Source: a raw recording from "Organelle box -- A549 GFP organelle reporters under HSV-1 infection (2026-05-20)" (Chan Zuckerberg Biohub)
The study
Live A549 human lung adenocarcinoma cells, each well carrying one GFP-tagged organelle marker, were left uninfected or given mCherry-tagged herpes simplex virus 1 (HSV-1) at MOI 3, and imaged by spinning-disk confocal every 3 h. The collection allows organelles to be compared with and without infection.

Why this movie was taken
It is one field of the uninfected control well D2 for the MAP4 marker; infected fields are in well C2. Top left: GFP-tagged MAP4 (microtubules), a maximum projection that may not span the cells' whole depth. Top right: label-free phase, one plane, reconstructed from brightfield. Bottom left: the virus's mCherry channel, one plane; this signal fills infected cells. Bottom right: Hoechst (DNA), one plane. Scale 0.349 µm per pixel. Only 3 frames, at 0, 3 and 6 h after virus was added to the infected wells; later frames had no cells in focus and were cut. Cells can move, divide or detach unseen between frames. Fluorescence is shown at fixed contrast with gamma 0.7, and the brightest parts can saturate. Bleaching, drift and focus are uncorrected. Fields of one well may overlap and are not independent replicates. The field was not chosen for any event.

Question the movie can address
What do the microtubule marker, cell outlines and nuclei look like over 6 h without virus, as a baseline for the infected well?

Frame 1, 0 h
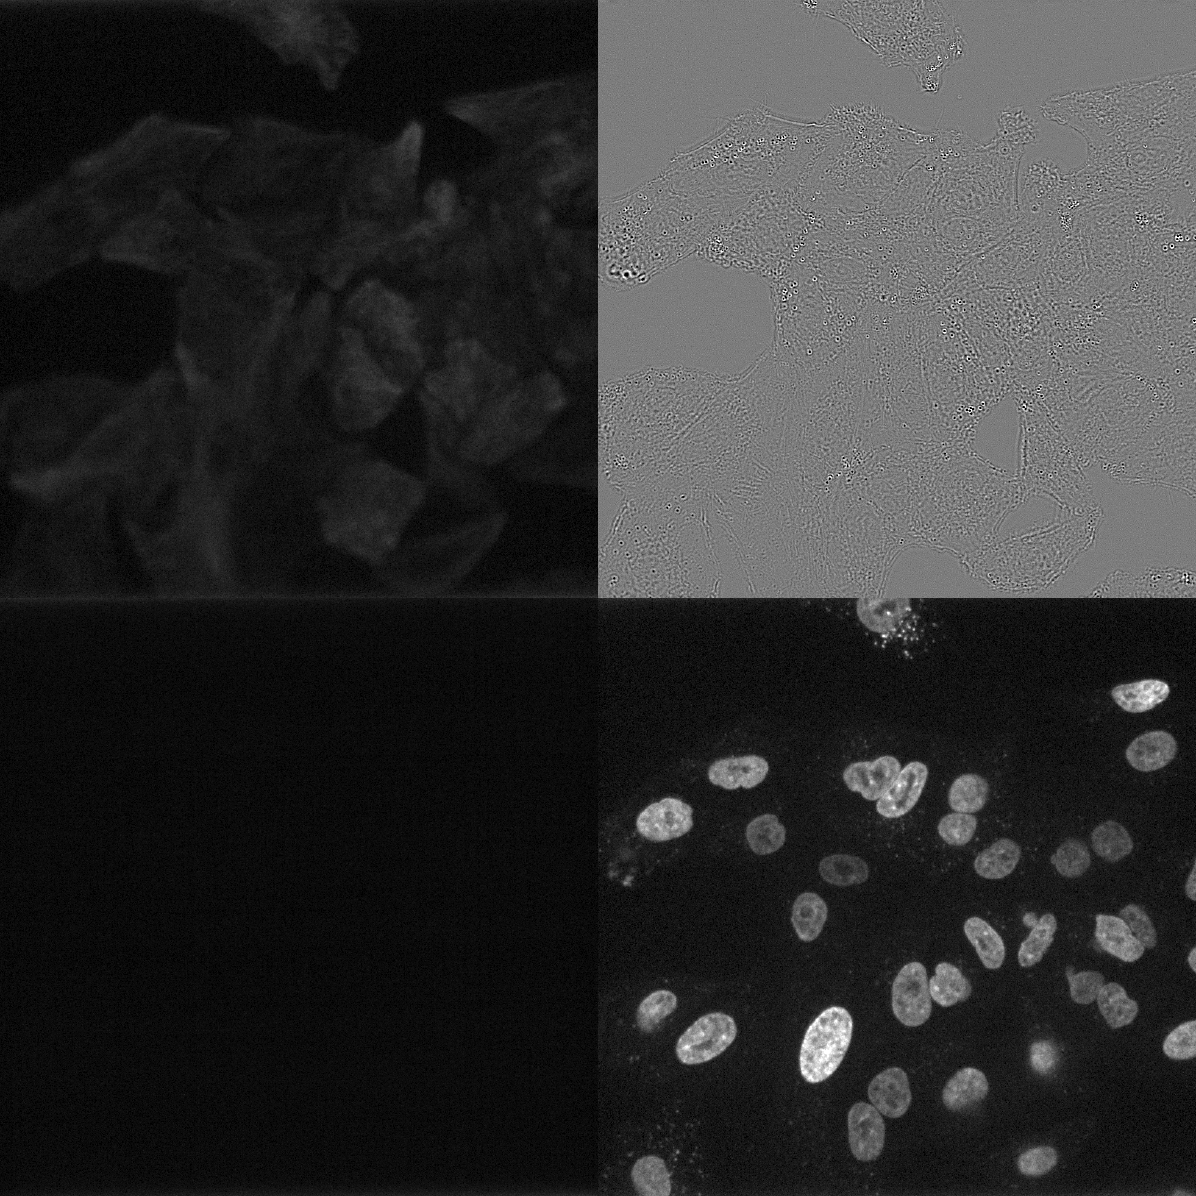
These A549 cells, from a lung adenocarcinoma, are spread and mostly in interphase, forming an epithelial-like sheet with gaps. MAP4 binds along microtubules and stabilises them; the array supports cell shape and carries motor-driven cargo. In other work, incoming HSV-1 capsids recruit dynein and ride these tracks to the nucleus (PMC6950448), and later the viral protein ICP0 dismantles the array (PMC2882321). This uninfected well shows how cells and nuclei look and vary without virus.

MAP4-GFP is weak and blurred, giving only faint streaks along some elongated cells. The imaged planes probably miss much of the microtubule layer, because other fields of this well brighten and show filament networks once in focus; low signal here is not evidence of a sparse array. Differences between neighbours probably reflect unequal expression, with cell thickness contributing. Phase shows flat, granular cells touching over most of the sheet, with free margins facing open substrate. Two granular knobs flanking a notch in the upper margin lack a nucleus but carry MAP4-GFP that runs into neighbouring cells, so they are probably blunt or retracting cell ends.

Most nuclei are smooth ovals with dark nucleoli, and no clear mitotic figures are visible. A few are lobed or carry small buds, as expected in an aneuploid cancer line. Hoechst varies widely, perhaps through DNA content, dye efflux or focus. Puncta beside some nuclei may be dye in lysosomes or cytoplasmic DNA. The mCherry channel is dark, as expected without virus.

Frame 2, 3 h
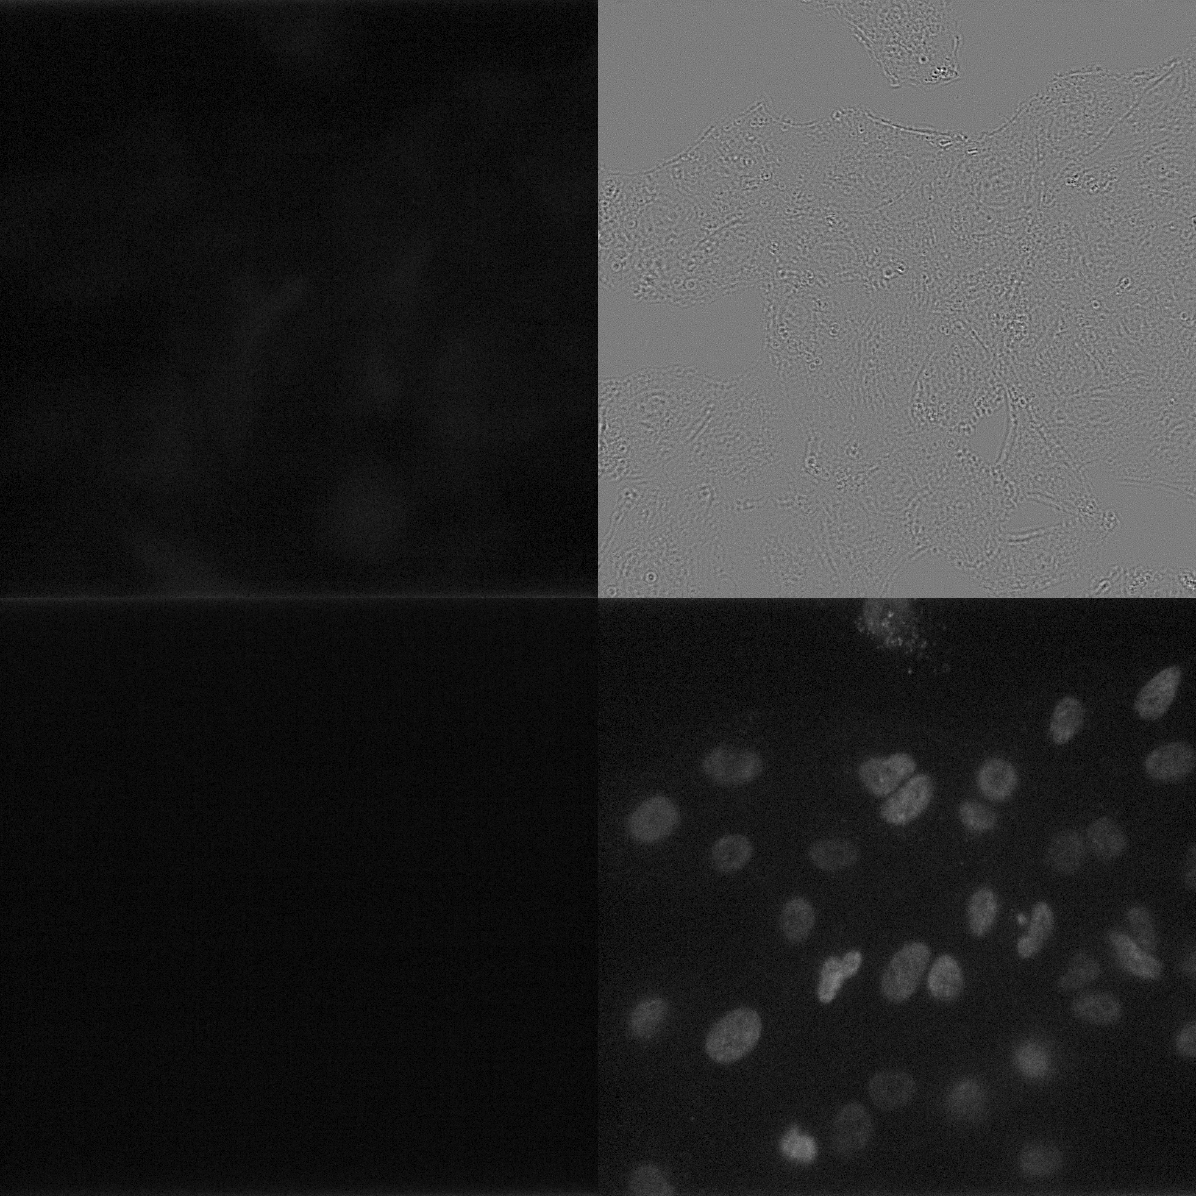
One cell has probably divided unseen. The largest, most Hoechst-rich nucleus, in the lower sheet, is gone, and two compact, lobed nuclei, each about half its area, lie on either side of its former position, about 60 µm apart. They are the most strongly Hoechst-stained nuclei in this blurred frame. This suggests the mother was in G2 with replicated DNA, and that its daughters are in early G1, already moved apart, before their nuclei have rounded out and expanded. Uninfected cells are therefore still cycling.

The sheet has also filled the notch in its upper margin. A nucleus now sits where open substrate was, and one just below is missing, so a neighbouring cell may have crawled in at roughly 14–18 µm/h, depending on which nucleus it was. The two granular knobs no longer stand out, perhaps because those cell ends respread as the notch closed. The small bud beside one nucleus persists as a separate body, consistent with a micronucleus. Nuclei around the small gap in the lower sheet are still single.

MAP4-GFP has nearly vanished, but nuclei also blur and dim while cells stay spread, and other fields of this well dim in the same way at this time. Defocus shared across fields explains this better than microtubule loss.

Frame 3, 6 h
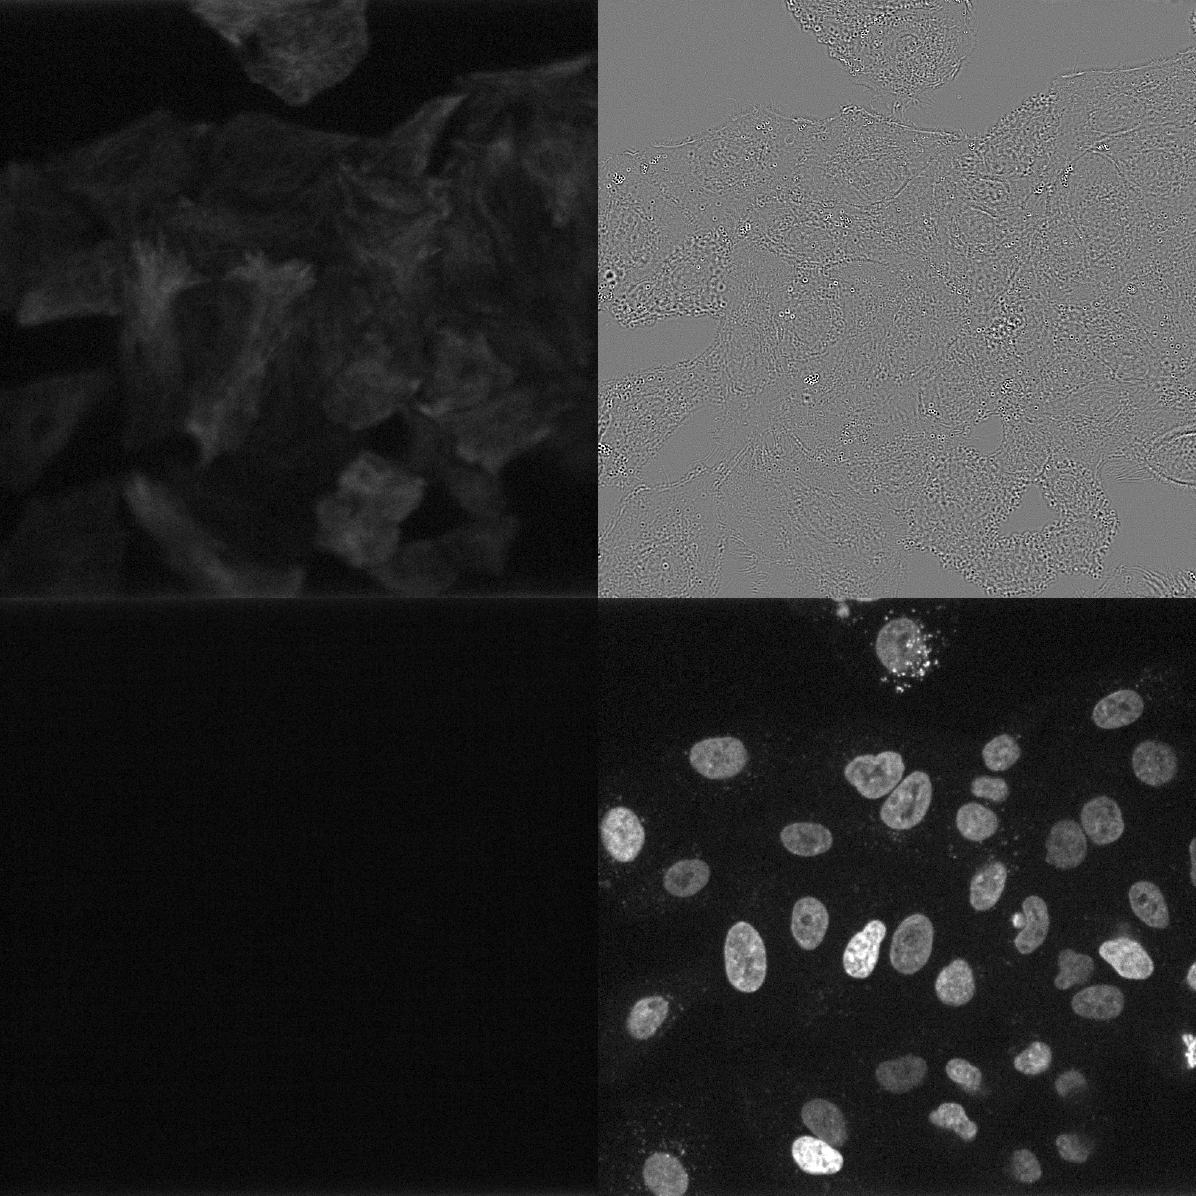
Several cells are dividing. Around the small gap in the lower sheet, three neighbouring nuclei that were single at 3 h have become three pairs of mostly smaller nuclei, 14–17 µm apart. The brightest MAP4-GFP cell there, a single polygon with one nucleus at 0 h, is now two lobes split by a cleft, each with its own nucleus. Recent division therefore fits better than nuclear fragmentation, though focus changes leave the fainter pairs less certain. At the sheet's far edge, a flat cell with an ordinary nucleus has become a rounded, refractile body with ragged, intensely stained DNA, almost certainly condensed mitotic chromosomes. Fine lines left on the substrate beside it may be retraction fibres. The two earlier presumed daughter nuclei are smoother and fuller but still strongly Hoechst-stained, which supports re-expansion in G1.

The MAP4 network is present after all, so loss of focus explains its disappearance at 3 h; bleaching cannot have been the main cause. Fibrous MAP4-GFP arrays run along elongated cells and fan out at some ends, as expected of bundled microtubules reaching the periphery.

Cells keep migrating: one large nucleus has probably moved about 27 µm toward the side gap, which has shrunk to about a quarter of its earlier area, while a slit has opened between cells near that nucleus's former position. The isolated cell extends protrusions toward the sheet. The putative micronucleus persists, and mCherry stays dark. This cycling, motility and nuclear variety are the uninfected baseline.

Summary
Uninfected A549 cells keep cycling and crawling as a loose epithelial-like sheet, supported by microtubules that MAP4 binds and stabilises. At 0 h most cells were spread and in interphase, with faint, blurred MAP4-GFP and nuclei of varied size, lobing and Hoechst intensity. By 3 h one large, Hoechst-rich nucleus had been replaced by two compact, lobed ones about 60 µm apart, probably daughters of an unseen division. The upper notch in the sheet had also closed, probably as a cell crawled in. By 6 h both presumed daughter nuclei were fuller, as expected during re-expansion in G1. Three neighbouring nuclei in the lower sheet had become three pairs, probably through recent divisions, and a flat cell at the sheet's far edge had rounded up with condensed, mitotic-looking DNA. The side gap had shrunk to about a quarter of its area. MAP4-GFP almost disappeared at 3 h, as in other fields of this well, but returned at 6 h as fibrous arrays, so its loss was mainly focal. mCherry stayed dark throughout, as expected without virus.

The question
The movie answers partly. At baseline, MAP4-GFP forms fibrous arrays that follow cell shape, fan out at some cell ends and differ in brightness between neighbours (clearest at 6 h). Their low brightness here is largely a matter of focus, since other fields of the well are brighter and show filament networks when sharp. Cells stay flat and mostly joined while gaps change shape, apart from the cell that rounds up for mitosis. Nuclei are mostly smooth ovals with dark nucleoli, with occasional lobes, buds and division. Rounding, lobing or bright DNA in the infected well is therefore not by itself evidence of infection, and neither is dim MAP4. The 3 h frame is too defocused for MAP4 or Hoechst intensity, and MAP4 intensity at 0 and 6 h should not be compared directly. One field, three frames and unresolved single microtubules give no rates or well-level variation, and this movie alone cannot show what infection changes.

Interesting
1. Neighbouring cells probably divided close together. In the lower sheet, beside the small gap, three nuclei at 0 and 3 h become three pairs of mostly smaller nuclei at 6 h, and the brightest MAP4 cell has split into two lobes, each with a nucleus. This could mean related cells cycling in step: in other human cancer cells, cycle lengths correlate out to second cousins (PMC7018508). Migration or improved focus could still mimic the fainter pairs. Confidence is fairly high for the bright cell, moderate for the other two and low for kinship; imaging every 5–10 min with a FUCCI cell-cycle reporter would test it.

2. One nucleus keeps a small DNA body beside it at 0, 3 and 6 h. It is probably a micronucleus from missegregated chromosomes. A ruptured one might engage cGAS before any virus arrives, though one reporter study found micronuclei to be poor activators of this pathway (PMC10837050). I am fairly confident of its persistence and moderately of its identity. Z-stacks with lamin B1, centromere and cGAS labelling would test it.

3. The isolated cell carries conspicuous Hoechst puncta near its nucleus in all frames. One sheet cell at the lower corner has about as many at 0 and 6 h, only fainter, while most others have few, so isolation alone does not explain them. They could be dye in lysosomes, mitochondrial DNA or mycoplasma. The cell-to-cell difference is clear, its cause uncertain; LysoTracker, TFAM labelling and mycoplasma PCR would separate these.

